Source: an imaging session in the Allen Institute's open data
# Selective responses fade in one patch of visual cortex as the wider circuit begins to burst

For half an hour, about 3,000 neurons in one mouse's primary visual cortex carried an almost flawless signal of which way a striped pattern was moving. They did so with restraint: a strong pattern excited a minority of cells and lowered the activity of the population as a whole.

In the second half hour the same patterns met a different circuit. A gentle rhythm slowed and broke into bursts. Gratings that had quieted the population now set it off. Most unexpectedly, neurons in the middle of the imaged tissue lost nearly three quarters of their selective response, while neurons some 200 µm to one side kept nearly all of theirs. Drowsiness or habituation might explain a general decline, but they do not easily explain one with an address. My best guess is that the tissue was locally disturbed, possibly by the imaging light. The first half of the session is therefore the better guide to normal cortex, and the second shows how such a circuit can come apart.

## The circuit and the experiment

Primary visual cortex receives the eye's signals through the thalamus, mainly in layer 4, and passes them up to layers 2 and 3. Many of its excitatory cells respond to edges of one orientation or one direction of motion. Inhibitory cells hold this activity in check. Layer 1, at the surface, contains a sparse population of inhibitory cells among fibres from distant brain regions.

The mouse, a male of six and a half months, made the calcium indicator jGCaMP8s in excitatory and inhibitory neurons alike, so the two cannot be told apart here. The indicator was tethered to ribosomes, which concentrates it in cell bodies. A two-photon microscope followed 3,034 neurons in eight stacked planes, each 400 µm square, from 43 to 326 µm deep. Activity is given as the percentage change in fluorescence (ΔF/F), which a constant detector background probably shrinks severalfold here.

The mouse had no task. It watched gratings drift in eight directions, each for two seconds, with one second of grey between them. A first 14-minute block varied contrast from 5 to 80%. A second varied the drift rate from 1 to 15 cycles per second (Hz) at 80% contrast. After six minutes of grey screen, both kinds of block were repeated. The mouse mostly sat still, moving its wheel in short bouts for 7% of the time.

In the first two blocks, 53% and 60% of neurons distinguished among the directions. The population identified the direction on all 550 grating trials, each judged from a readout trained on other trials, where guessing would get one in eight.

## Selective responses faded in one patch

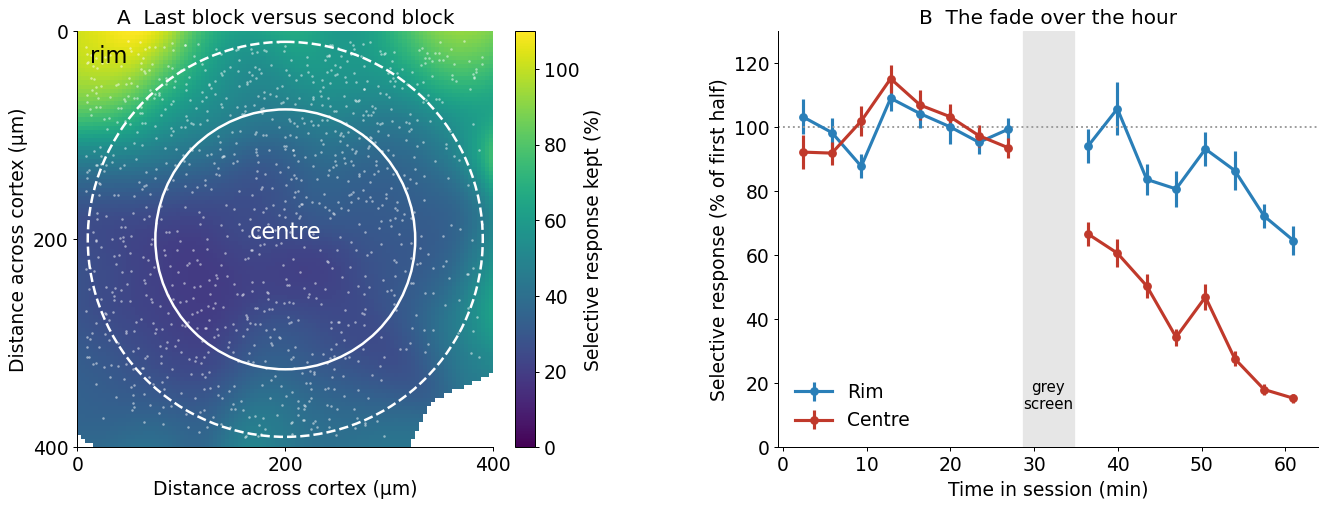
*Left: the response that tuned cells (dots) retained, viewed from above with depths pooled. Right: its time course in the centre and at the rim, with standard errors.*

A cell's selective response is the amount by which its preferred direction drives it more than the directions at right angles. Of the cells that were clearly tuned in the first block, 379 lay within 125 µm of the centre of the field and 203 lay on the rim, more than 190 µm out. In the second block the two groups responded about equally, at 8.8% and 9.5% ΔF/F.

When the same gratings returned in the last block, central cells kept 28% of that response (95% interval 25 to 31%). Rim cells kept 76% (68 to 85%). The centre fared worse in all seven planes below layer 1, so the fade ran through at least 240 µm of depth. It was lopsided, however. About 70% of the rim cells lay along one side and kept over 90% of their response. The rest of the rim kept only about 40%, so the patch probably extended beyond the field.

The loss was progressive. Central responses stood at 94% of their first-half level at minute 27, at 67% by minute 36 and at 15% by minute 61. The rim declined later and less, ending at 65%. Cells mostly kept their preferences as they weakened: 68% of central cells still favoured their original orientation, compared with 84% in the second block. Even so, information was lost. Groups of 300 central cells identified direction on 97% of trials in the second block and 62% in the last. Rim groups went from 97% to 90%.

The ordinary explanations fit poorly. Centre and rim saw the same gratings equally often, which argues against habituation. The focus shifted by no more than 1.5 µm. Resting fluorescence in the centre fell by only about 12%, and bright and dim cells faded alike. The indicator there could still report activity, since the swings of the central population grew 1.5-fold over the hour, against 1.8-fold at the rim. The difference also remained whether the glow of surrounding tissue was left in or fully subtracted.

Rousing did not help. Early on, central responses were about a third larger when the mouse moved. In the last block they were at 23% of their early level around movements and 30% during stillness.

Because the cortex maps visual space, a drooping eyelid could also silence one patch. But the loss was not confined to gratings. Central cells that had been activated by the mouse's own movements lost that response entirely, going from 4.2% ΔF/F to about zero, while their counterparts on the rim kept about a quarter. This gap had already opened on the plain grey screen, which a problem with the eye would not readily explain.

The cause thus probably lay in the tissue. Other work shows that sustained illumination at the wavelength used here heats the brain and, at high power, damages it (Podgorski and Ranganathan, 2016, as summarised by Wang and colleagues, 2020). Heat should build up most in the interior of a scanned region. But the power reaching this brain is unknown, and the delayed onset and lopsided shape would also fit a local problem with blood supply. Injury by light remains a guess.

## Gratings first quieted the population and later set it off

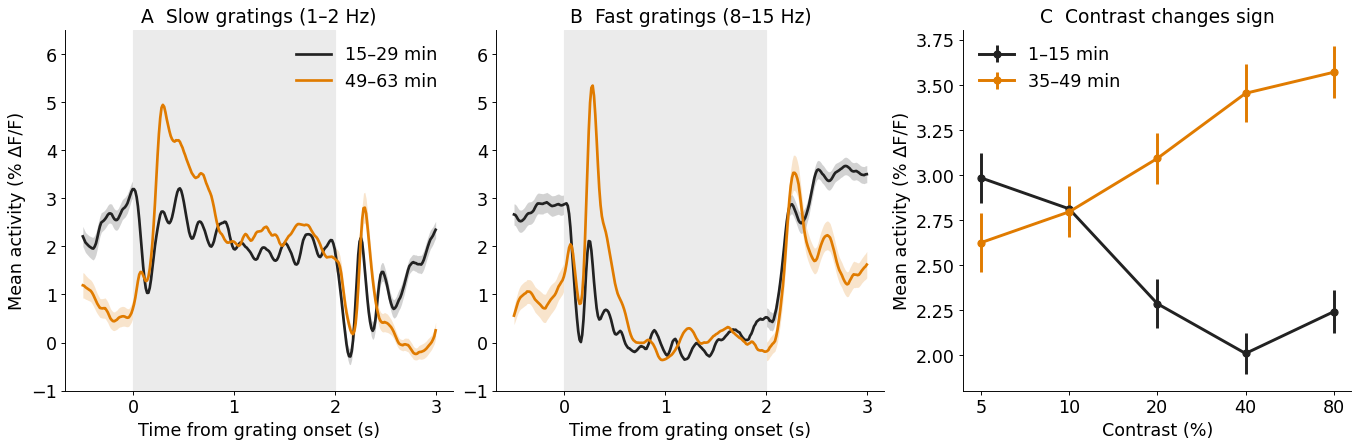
*Average activity of all neurons, early (black) and late (orange). Grey shading marks the grating.*

In the first block, raising contrast from 5% to 80% lowered mean activity from 3.0% to 2.2% ΔF/F. Activity fell with contrast in 31% of neurons and rose in only 7%, where chance would give about 0.5% for each. With the surrounding glow fully subtracted, the figures were 22% and 10%. The decline was just as clear when the mouse was still.

Fast motion quieted the circuit further. A 15 Hz grating took mean activity from 2.9% to about zero, suppressing 53% of neurons (36% without the glow) and exciting 4%. When it ended, the population rebounded to 3.8%. Suppression was quick: after the onset of a strong grating, activity began to fall within a tenth of a second and reached a trough at about 0.15 seconds. That is too fast for blood vessels to have dimmed the image.

The likely mechanism is inhibition recruited by a large, strong stimulus. It would remove the background firing of most cells and leave the well-matched ones standing out. The rebound could reflect release from that inhibition.

By the third block the sign had reversed. Contrast now raised mean activity from 2.6% to 3.6%. Activity rose with contrast in 23% of neurons and fell in under 3%. In the last block, the onset of a grating triggered a burst that peaked at about 0.28 seconds. Across trials it recruited 81% of neurons (51% without the glow), against 11% in the second block.

Inhibition had not simply vanished. The early dip was still there, and fast gratings still pushed activity to the floor once the burst had passed. Background activity between gratings fell from 2.6% in the second block to 0.9% in the last, but this came too late to explain the reversal. In the third block the background was still about 2.5%, yet activity just after a strong grating's onset had already doubled. More probably, the network had become prone to collective discharges that any strong input could trigger. This reversal reached centre and rim alike, so it need not share a cause with the local fade.

## A rhythm slowed and broke into bursts

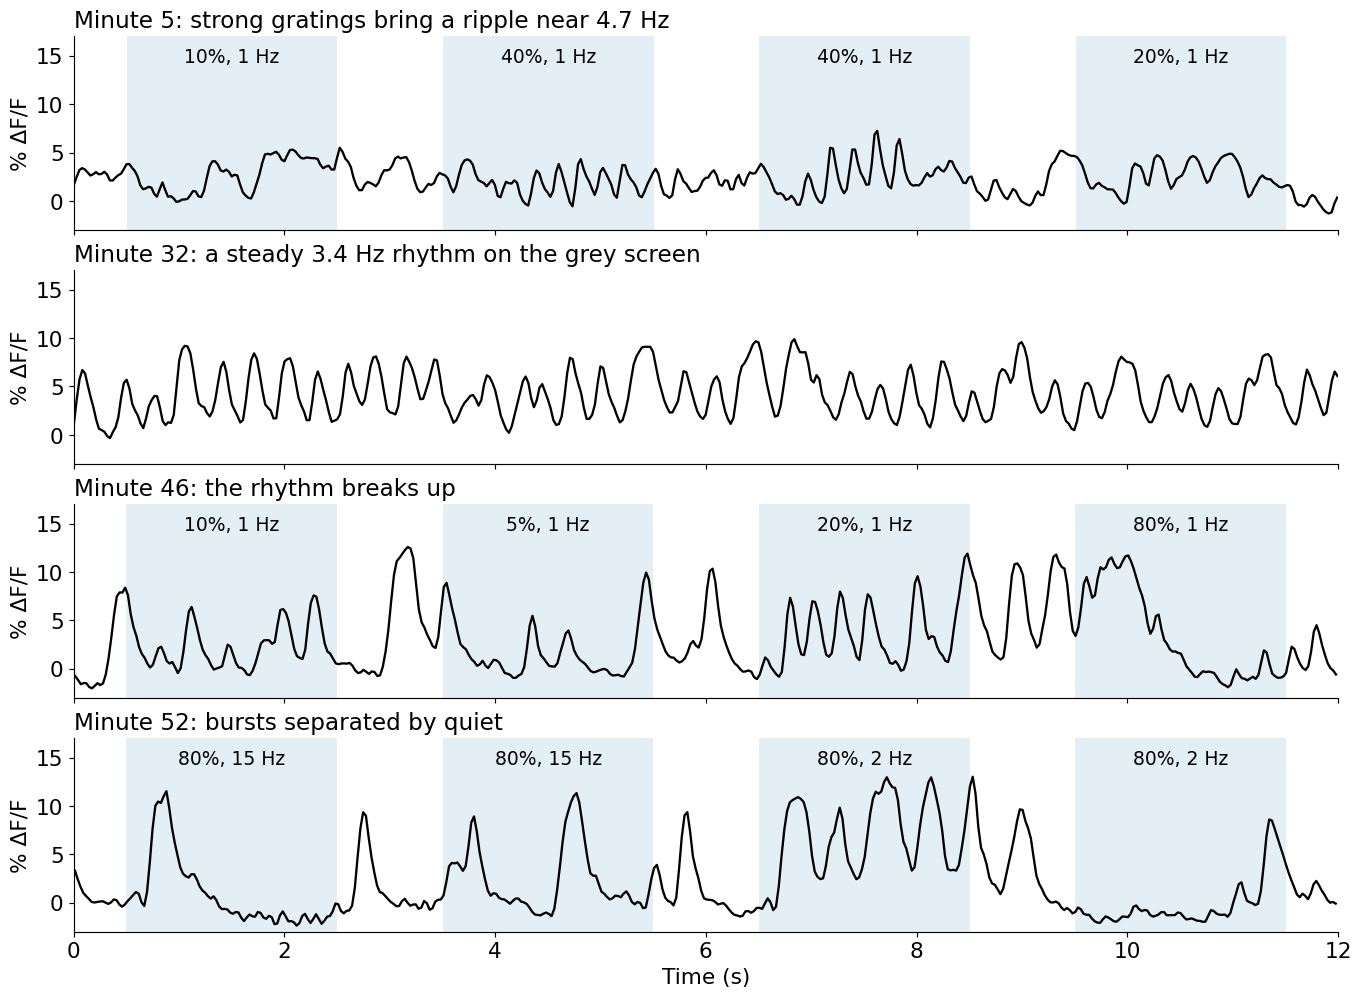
*Four 12-second samples of population activity. Blue bands are gratings, labelled with contrast and drift rate.*

From the first minutes, strong gratings made the population oscillate at 4.7 Hz. The brain supplied this frequency itself, since the gratings drifted at only 1 Hz. The oscillation was about 1.7 times larger at the highest contrast than at the lowest. Movement damped it in 26 of 28 bouts in the first half, typically by 30%.

Under similar gratings, the rhythm slowed to 4.2 Hz in the second block and 3.8 Hz in the third, and had no distinct peak in the last. The stimulus also affected the pace: gratings drifting at 2 to 4 Hz drew a rhythm near 4.9 Hz in the second block, and still near 4.4 Hz in the last.

During the grey interval the rhythm ran almost continuously at about 3.4 Hz, and there movement barely affected it. Between half and four fifths of neurons followed it, depending on how strictly the surrounding glow is discounted. Over 99% of those cells rose and fell within a quarter cycle of the common beat. Cells at 286 µm led those at 84 µm by about 23 milliseconds. Each wave may have entered at depth and spread upward, unless calcium simply changes faster in deep cells.

Later the waves became larger and irregular. Population surges of at least 7.5% ΔF/F occurred once a minute in the first block, three times a minute in the second, and about 25 times a minute in the last two. Each late surge lasted roughly a fifth of a second.

Rhythms of 3 to 5 Hz are known in the visual cortex of awake mice. They reduce the responsiveness of cortical neurons (Einstein and colleagues, 2017) and have been tied to the loop between thalamus and cortex (Nestvogel and McCormick, 2022). The early rhythm here is probably the same phenomenon. The late alternation of bursts and quiet resembles drowsy cortex, and movement did damp the slow swings in 16 of 18 bouts in the last block, so arousal probably contributed. Against simple sleepiness, the mouse moved about twice as much in the second half as in the first.

## Neurons increasingly fluctuated as one group

Neurons vary from one showing of a grating to the next, and part of that variation is shared. Slow drifts aside, the average correlation between pairs climbed across the four blocks from 0.04 to 0.06, 0.09 and 0.15. With the surrounding glow fully subtracted the values were about half as large, but they still roughly tripled. A single common fluctuation accounted for 6% of the trial-to-trial variation at first and 17% at the end.

In the first block, cells preferring the same orientation were more correlated than cells with perpendicular preferences, at 0.057 against 0.041. Near neighbours had a similar small advantage over cells more than 250 µm apart. The advantage of like-tuned pairs survived to the end, at 0.161 against 0.139. The probable reading is that similarly tuned cells kept their shared inputs, while the bursts added a much larger influence common to all.

## Depth divided the labour

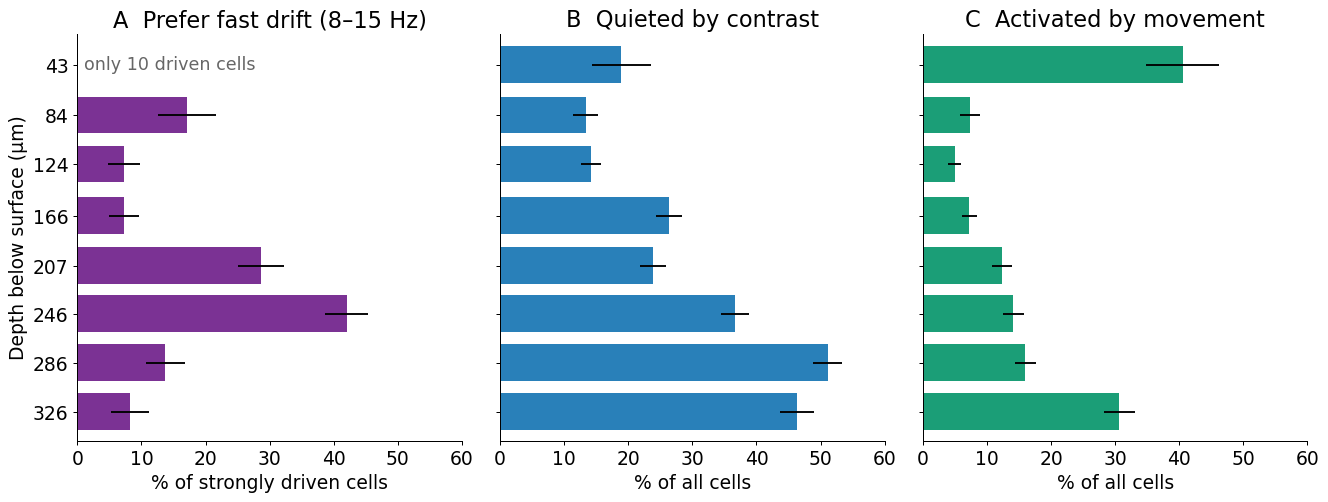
*Three properties by depth, all from the first half of the session. Error bars are standard errors.*

Although fast gratings quieted the circuit as a whole, cells that favoured them were concentrated in a thin band. At 246 µm, 42% of strongly driven cells (92 of 219) preferred 8 or 15 Hz, as did about half of the most responsive. The share was 29% one plane higher, 14% one plane lower and only 7% at 124 µm. The band extended through all four quarters of the field, at 33 to 56%.

These were reliable, selective cells. Of those that preferred fast drift on half of the trials, about four fifths did so on the other half, and 91% of fast-preferring cells were tuned for orientation or direction. Few kept this response through the later changes, but two thirds of the cells that preferred fast drift in the last block lay at 207 or 246 µm.

This depth is probably near the border of layers 3 and 4. Thalamic neurons follow faster changes than most cortical neurons do, so the band may consist of cells close to a fast thalamic input that is filtered out on the way to the surface. Neither the layers nor the inputs were identified here.

The decline with contrast had a different profile. It affected 13% of neurons at 84 and 124 µm and about 40 to 50% in the three deepest planes (30 to 40% without the glow). With similar gratings, Millman and colleagues (2020) also found layer 2/3 excitatory cells less active at high contrast than at low. But suppression below the grey-screen level was common only in one class of inhibitory cell, the VIP cells. Here 19% of all neurons fell below their preceding grey level at 80% contrast, far too many to be VIP cells alone. A more sensitive indicator may be revealing background firing, and its removal, that was harder to see before.

Movement acted most at the two ends of the stack. It activated 41% of the 74 cells in layer 1 and 30% of cells at 326 µm. In between, the share rose with depth from about 5% to 16%. Small bright specks in the layer 1 plane seldom followed movement (1 of 26), which argues against mere shifting of the image. Layer 1 cells probably reflect arousal signals arriving from elsewhere in the brain.

## Faint gratings were enough, and repetition cost little

At 5% contrast, the population identified the direction on all 59 trials of the first block. Many cells actually favoured faint patterns. Of 644 strongly driven cells, 31% responded best at 5 or 10% contrast (21% without the glow), and about two thirds of such preferences held up on separate trials. Millman and colleagues proposed that VIP cells relieve inhibition when stimuli are weak, and that somatostatin cells impose it when stimuli are strong. The same arrangement could produce both the sensitivity and the suppression seen here.

Adaptation over seconds was hard to find. In the second block, the selective response grew from 8.5% ΔF/F early in a grating to 11.2% near its end, although accumulating calcium could hide some decline in firing. When a direction happened to be shown twice running, the second response was 100% and 107% of its usual size in the first two blocks. Only 27 such repeats were suitable for comparison, so a small effect could have been missed.

## Two cells held high calcium for a minute or more

Two neurons behaved like no others. At minute 35, a cell at 84 µm brightened within a few seconds and stayed bright for 118 seconds. At minute 52, a cell at 166 µm did the same for just over a minute. Both reached three to six times their resting brightness, depending on how background light is counted. Both came back down, though the first took over ten minutes to settle fully. Their neighbours did not join in, and the mouse was nearly or entirely still. No other neuron stayed comparably elevated for more than ten seconds.

The two lay almost one above the other, on a side where the fade reached the edge of the field. Such plateaus look more like a temporary failure to control calcium than like a response to two-second gratings. They fit the idea of stressed tissue, but two cells cannot establish it, and the thousands of others showed no such overload.

## What this session suggests

In its early state, this cortex combined sharp selectivity with broad suppression, and it sorted fast motion, suppression and movement signals by depth. Its later state shows that total activity can be a poor guide to how well a circuit is working. The population answered gratings with large bursts in the very block in which its central cells said least about them.

All of this comes from one hour in one mouse, without measurements of pupil size, tissue temperature or electrical activity. The local fade is well supported, but its cause is not established. Shifting the imaged field on another day would be a direct test. A fade caused by the light should move with the field, and one belonging to the tissue should stay where it was.

